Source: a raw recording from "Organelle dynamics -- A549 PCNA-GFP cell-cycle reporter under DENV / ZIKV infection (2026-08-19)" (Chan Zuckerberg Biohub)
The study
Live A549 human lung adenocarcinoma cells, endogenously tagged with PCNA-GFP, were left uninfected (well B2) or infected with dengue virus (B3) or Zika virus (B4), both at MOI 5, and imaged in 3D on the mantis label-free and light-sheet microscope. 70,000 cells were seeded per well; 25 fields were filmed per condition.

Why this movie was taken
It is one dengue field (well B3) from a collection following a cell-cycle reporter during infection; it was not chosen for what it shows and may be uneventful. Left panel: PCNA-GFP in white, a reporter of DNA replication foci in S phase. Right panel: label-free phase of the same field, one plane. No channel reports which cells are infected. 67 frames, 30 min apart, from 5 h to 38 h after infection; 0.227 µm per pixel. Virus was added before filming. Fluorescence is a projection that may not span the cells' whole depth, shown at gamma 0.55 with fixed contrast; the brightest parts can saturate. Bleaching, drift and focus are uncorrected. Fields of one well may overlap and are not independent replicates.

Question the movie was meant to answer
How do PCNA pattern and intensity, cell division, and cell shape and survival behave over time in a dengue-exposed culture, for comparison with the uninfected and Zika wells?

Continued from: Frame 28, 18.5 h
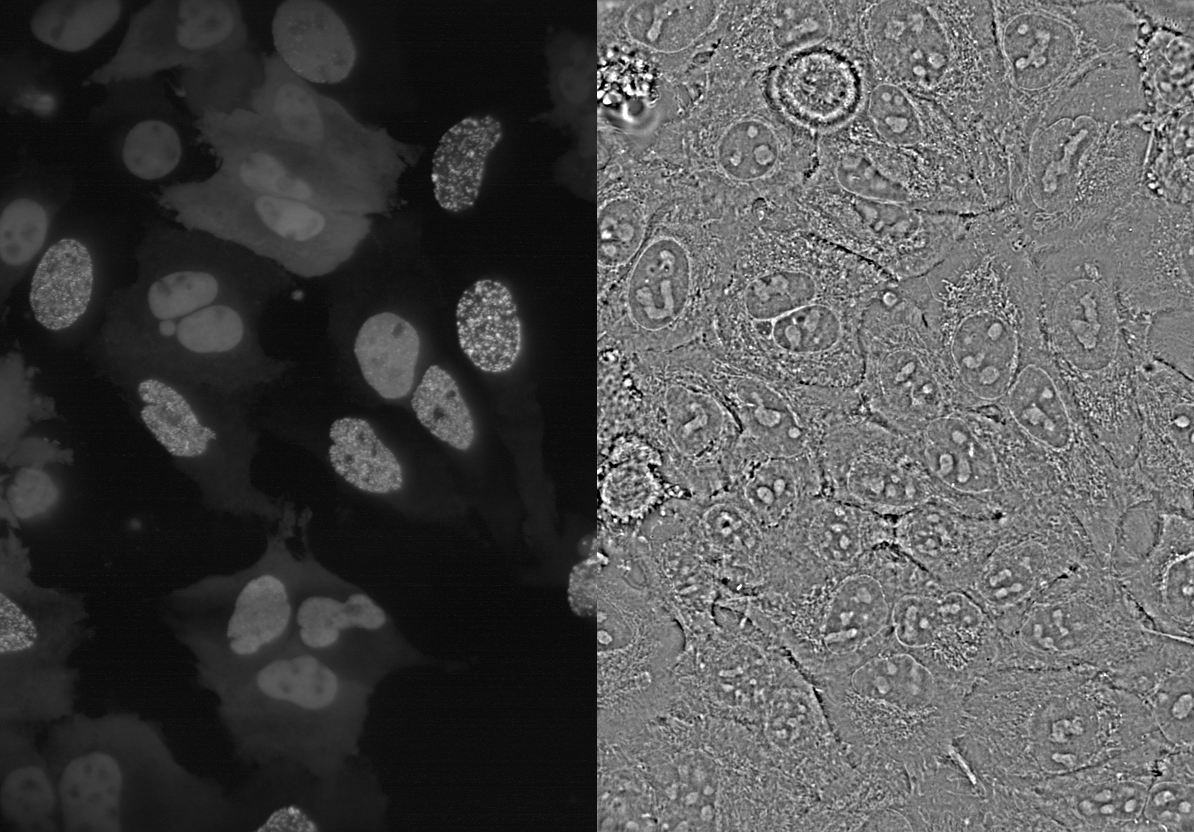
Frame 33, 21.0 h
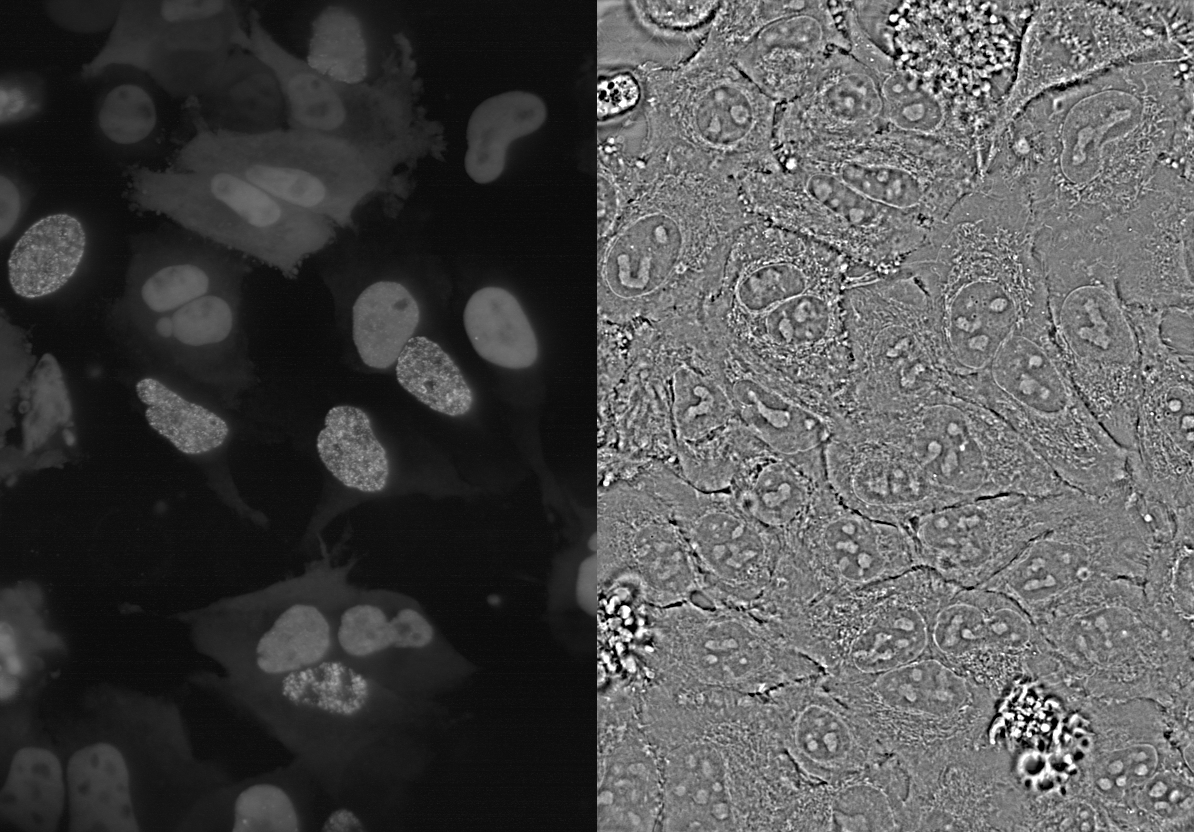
S-phase exit continues, but one cell is now very probably dying. In the two right-hand nuclei, PCNA gathers into fewer, brighter spots until 20.0 h, then becomes almost smooth by 20.5 h in both: late forks finishing, with entry into G2. Their S phases lasted about 14.5 and 12 h, since their foci first appeared at 6.0 and 8.5 h. The elongated left nucleus and two near the centre keep dense fine foci, still replicating over six hours after theirs appeared.

The lowest nucleus of the lower cluster, formed by the division at 12.0 h, gains foci between 19.5 and 20.0 h. S entry after about eight hours of G1 is most likely; damage-associated PCNA is possible, but the foci spread through the whole nucleus.

The bubbly upper-left cell shrinks, contains separate PCNA-bearing bodies and yields no daughters, favouring apoptosis. Other blebbing cells appear at lower right, the left edge and the top; their fate and infection status are unknown.

The top mitotic cell has divided by 19.0 h. Its daughters look dim because the nuclear PCNA pool of the modestly bright coarse-focus nucleus has spread through the whole cell.

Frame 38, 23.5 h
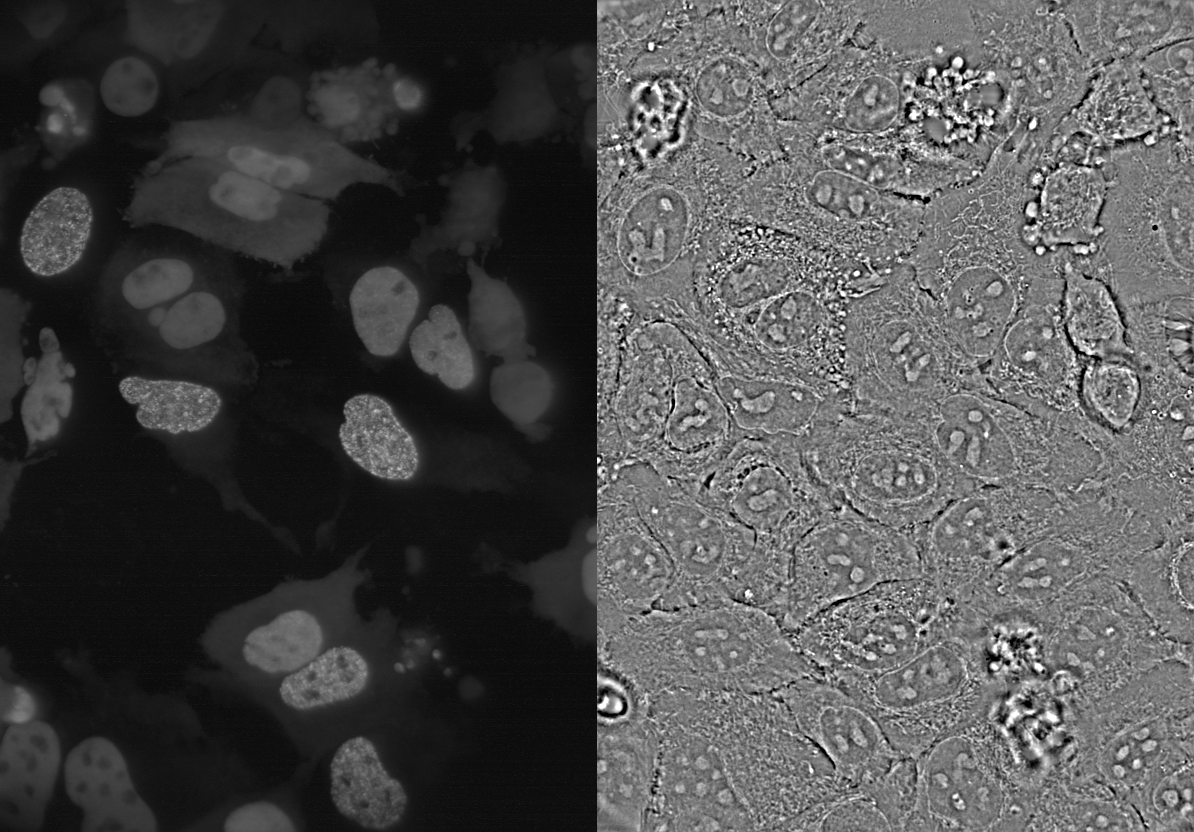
Death and division now run side by side. The two right-hand cells that lost their foci at 20.5 h reach metaphase together at 23.0 h, each chromosome plate a dark band excluding PCNA, and both are dividing by 23.5 h. Their G2 phases match at about 2.5 h although they entered S about 2.5 h apart, so the synchrony may be chance.

One central nucleus thins from dense foci to sparse spots by 22.5 h and is nearly smooth by 23.5 h. Its foci lasted only about 8 h and never gathered into few, large ones, so it may have stopped replicating early rather than finished. The other, and the elongated left nucleus, still carry dense foci about nine hours after these appeared, within the 12 to 14.5 h that the right-hand nuclei needed.

The dumbbell nucleus in the lower cluster collapses at 21.5 h as its cell blebs, and breaks into PCNA-bearing bodies by 22.0 h, favouring apoptosis. Its constriction was therefore probably an early sign of nuclear failure rather than mere pressure, and its short S phase may have been aborted. A large, dim upper cell retracts and blebs at 23.5 h, probably also dying. Granules thicken around the central daughters' nuclei, perhaps stress vesicles or lipid droplets; infection remains unproven.

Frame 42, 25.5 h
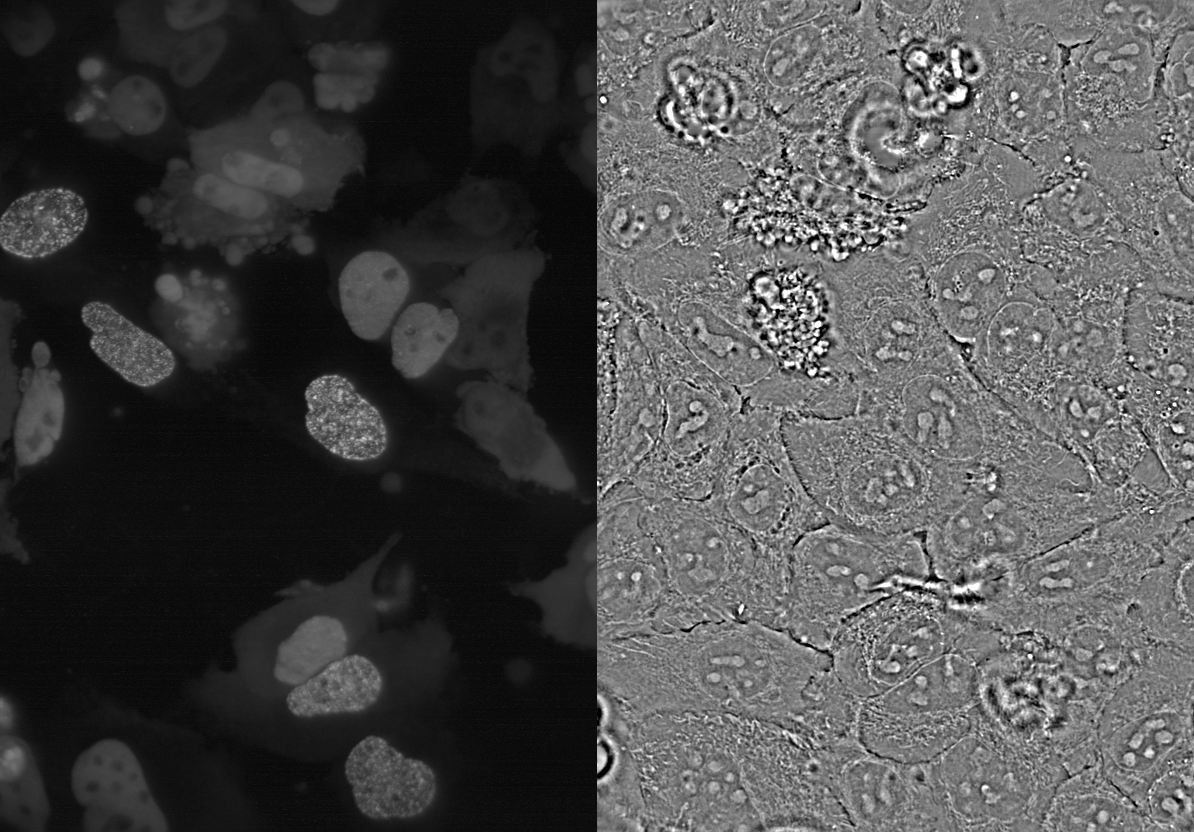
Cell death is spreading to cells that came through mitosis hours earlier. The central pair still has two smooth nuclei and a probable micronucleus at 24.0 h, but by 24.5 h it has collapsed into one blebbing, granular mass, whose PCNA breaks into separate bodies over the next hour. This favours apoptosis. Collapse as a single unit supports the idea that the two nuclei shared one cytoplasm after failed cytokinesis. The thickened perinuclear granules were probably early stress. Missegregation and infection are both possible causes.

Just above, one of the lobed cell's slow-recovering daughters suddenly blebs along its edge at 25.5 h, though its nucleus is still intact. A PCNA-bearing body, probably from the dying cell beside this pair, comes to overlie its sister and fades, perhaps after engulfment.

Elsewhere cycling continues. The newly divided right-hand cells flatten, with PCNA still largely outside their nuclei. The two smooth central nuclei remain undivided; neither showed a late-S pattern before its foci faded, so G2 is uncertain. The elongated left nucleus keeps dense foci after 11 h, still an ordinary length beside the 12 to 14.5 h of the right-hand nuclei.

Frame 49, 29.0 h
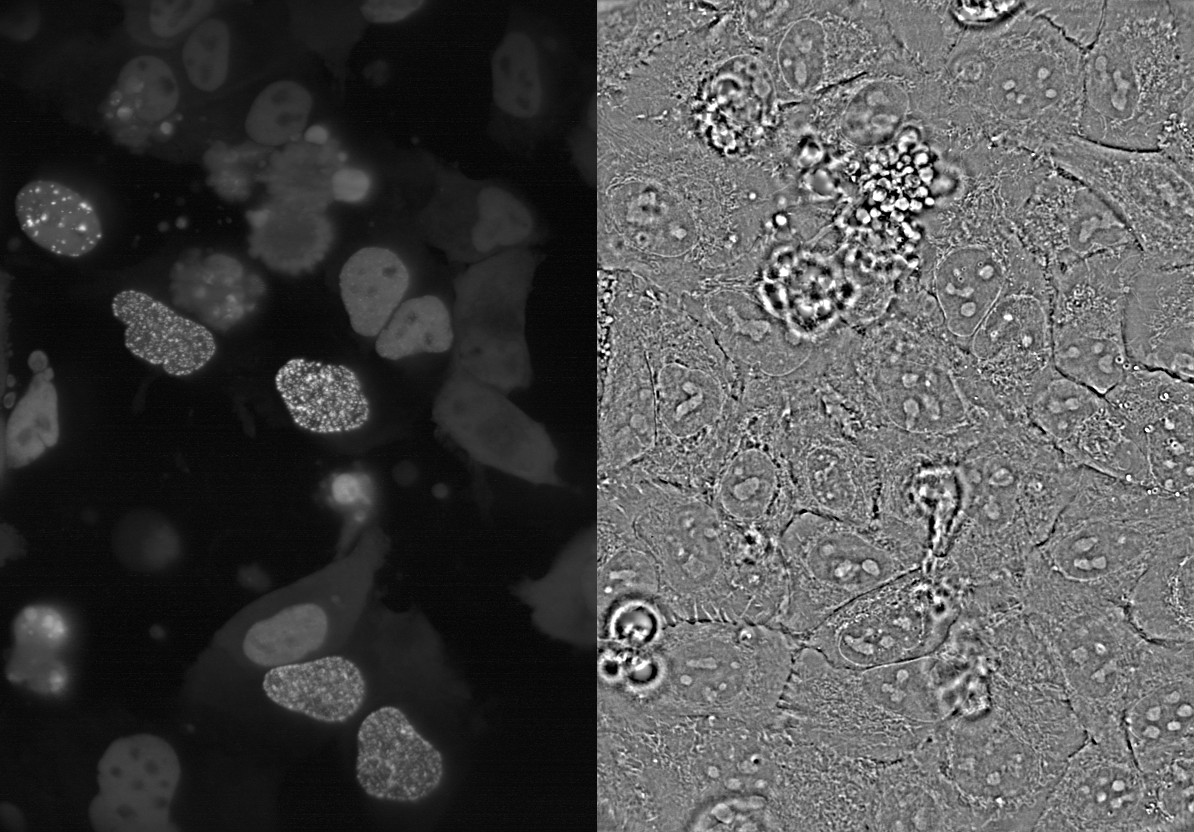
Death now takes both slow-recovering daughters of the lobed cell, while replication and division continue nearby. The blebbing sister contracts into a granular mass by 26.0 h. The other still has a recognisable nucleus at 27.0 h but loses it by 28.0 h, leaving clustered PCNA-bearing bodies that favour apoptosis. Inherited mitotic damage, infection or stress from dying neighbours could each contribute.

The upper-left nucleus goes from dense foci to a few large, bright spots by 29.0 h, reaching late S after at least 16 h of foci. The central replicating nucleus also coarsens, probably moving from mid to late S. The elongated nucleus still holds fine foci after about 14.5 h, while uninfected nuclei of this experiment mostly finish in 11.5 to 15.5 h, so it is late rather than clearly stalled. In the lower pair, the speckled nucleus brightens its foci, consistent with ongoing S.

Two nearly PCNA-negative cells round up by 26.5 h, divide by 27.0 h and respread by 28.0 h. By contrast, the paired smooth nuclei have not divided 12 and about 6 h after their foci faded, suggesting arrest after a curtailed S phase. Two right-hand daughters, from the lower of the two mitoses, keep largely cytoplasmic PCNA over five hours after division, whereas a daughter of the upper one has regained a clear nucleus.

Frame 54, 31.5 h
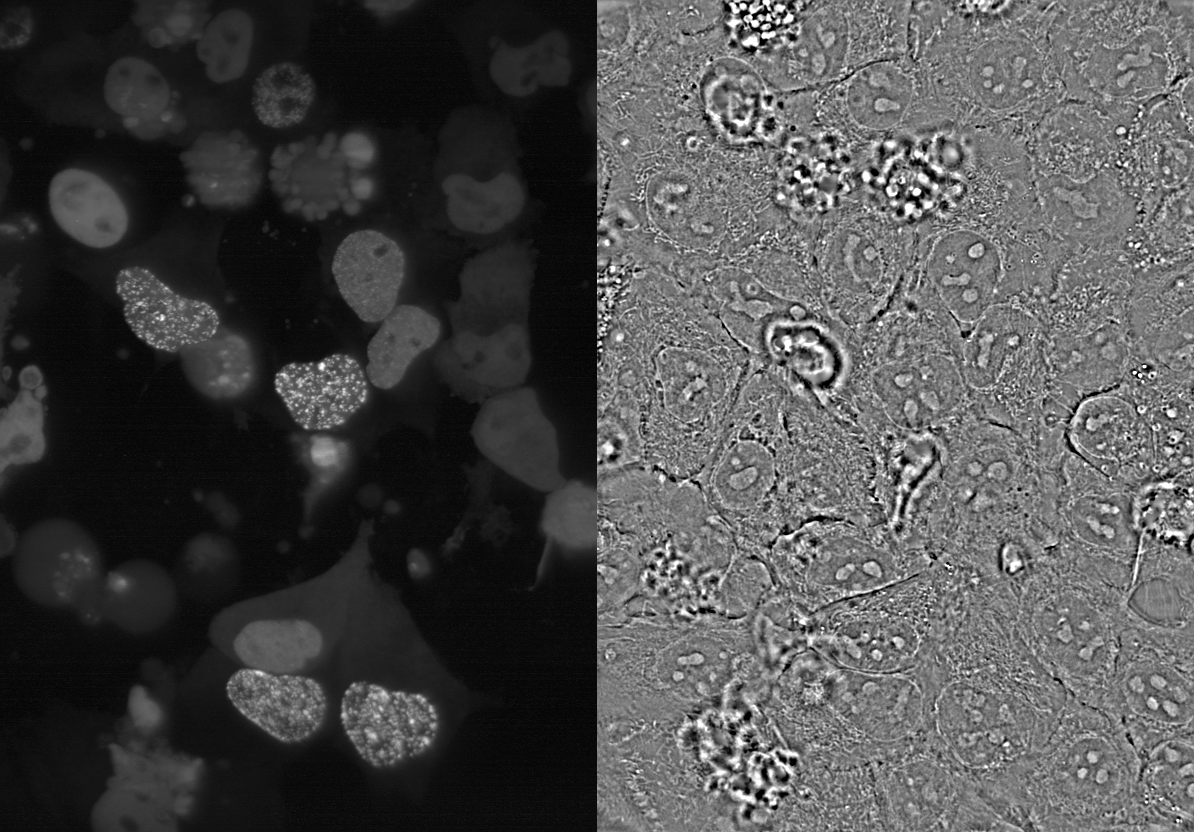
Death is gaining ground, yet surviving nuclei still enter, cross and leave S phase. At lower left a granular mass of PCNA-bearing lobes, with no nucleus or daughters of its own, comes to lie over the large smooth-nucleus cell from 29.5 h; that cell's dark nucleoli can still be made out beneath it, so the mass is most likely a dead cell from elsewhere. A cell at the top edge becomes a similar mass, and one at the right edge retracts and roughens, its fate still open. At left, two compact dead-cell bodies swell by 29.5 h into pale, smooth spheres around small bright remnants, probably secondary necrosis as their membranes lose osmotic control.

The upper-left nucleus sheds its large late-S foci within 30 min and stays smooth, probably in G2. A dim, smooth nucleus near the top gains foci by 30.0 h, most likely S entry. The elongated nucleus finally coarsens and brightens its foci after about 17 h, so it is probably slow rather than fully stalled. The lower pair's foci coarsen too, but the smooth central pair still has not divided.

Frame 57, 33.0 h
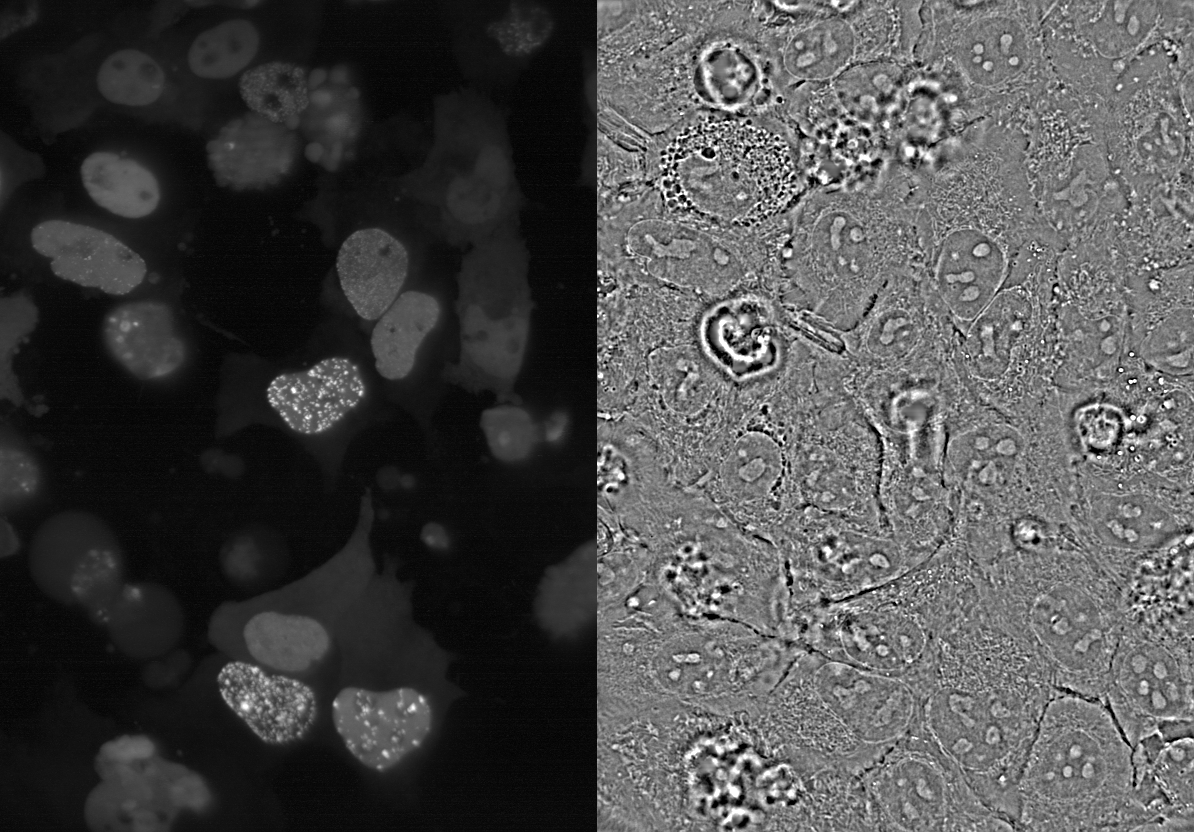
Replication seems to be ending in one of the slowest nuclei as death and stress spread. The elongated nucleus keeps dense PCNA foci until 32.0 h, thins to scattered dots by 32.5 h and is nearly smooth at 33.0 h. If this is the end of its S phase, it lasted about 18 h, and it did so without gathering its foci into few, large ones. The central nucleus, which entered S with it, is still replicating and carries coarser foci. In the lower pair, the right nucleus reaches a few large late-S spots and its neighbour's foci coarsen. A dim nucleus at the top right gains foci, probably entering S. The upper nucleus of the undivided central pair is faintly speckled, making its G2 assignment less certain.

One of the right-hand daughters, born at 23.5 h and never clearly restored to nuclear PCNA, collapses into a blebbing mass within 30 min at 32.0 h, then shrinks and fragments, favouring apoptosis. It is another cell that dies hours after a poorly recovered division. The retracting right-edge cell also becomes granular.

The upper-left cell that recently left S fills with perinuclear vesicles or droplets from 32.5 h, while its nucleus stays intact. This resembles the granules seen before the central cells died, but could reflect infection, other stress or uptake of debris.

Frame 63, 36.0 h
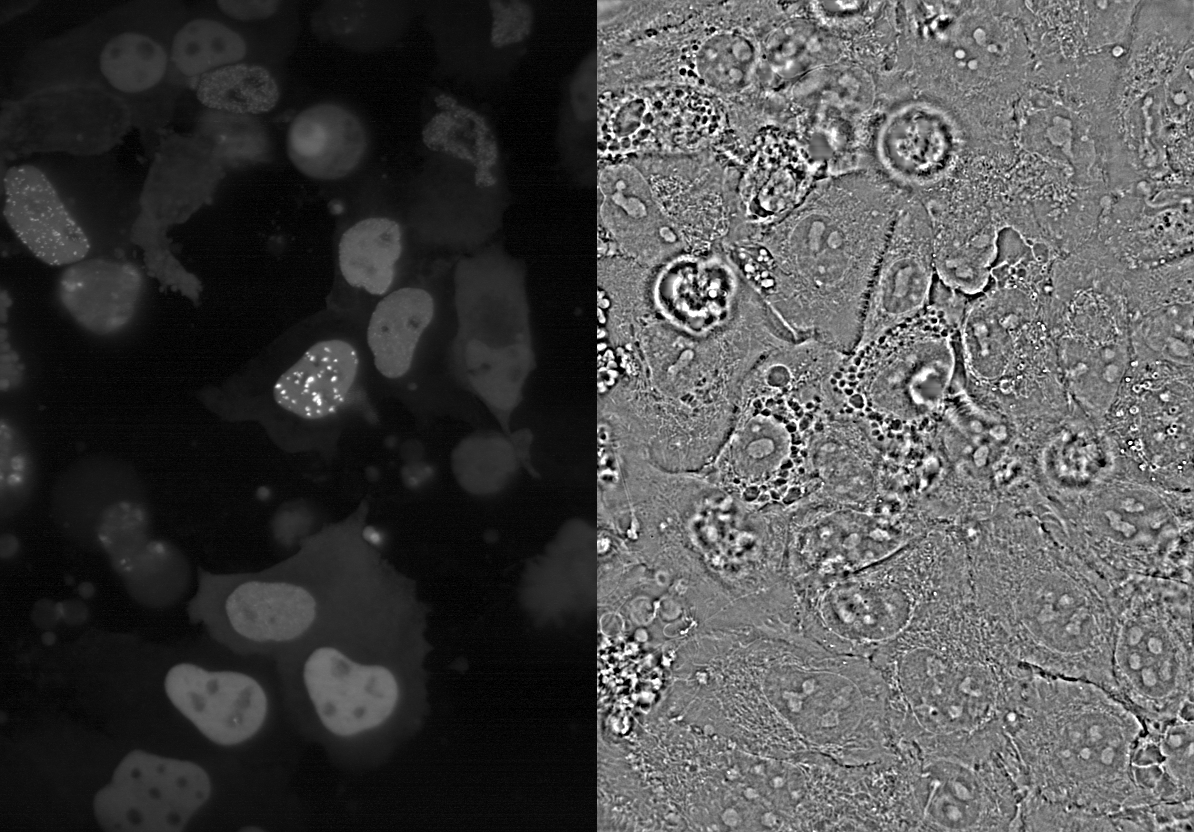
Replication ends abruptly in the lower pair while vesicle accumulation spreads to other cells. The right nucleus sheds its large late-S PCNA foci by 33.5 h. Its neighbour stays densely punctate until 34.5 h, has only scattered dots at 35.0 h and is smooth by 35.5 h, about 15 h after it entered S, so both are probably in G2. The central nucleus thins to fewer, larger foci, reaching late S more than 21 h after its foci appeared.

The elongated nucleus stays smooth at 33.5 and 34.0 h, then is punctate again by 34.5 h without dividing; resumed replication, re-replication or damage-associated PCNA could explain it.

The vesicle-laden upper-left cell rounds up and disperses its PCNA by 34.5 h. Two dim, vesicle-bearing cells lie there at 35.0 h and respread by 36.0 h, so it most likely divided, about five hours after leaving S, despite the vesicles. Vesicles now also crowd a nearly PCNA-negative cell and surround the central replicating nucleus, consistent with widening stress, though infection remains unproven.

At lower left, the dead mass moves off and leaves the large smooth nucleus with its nucleoli intact beneath.

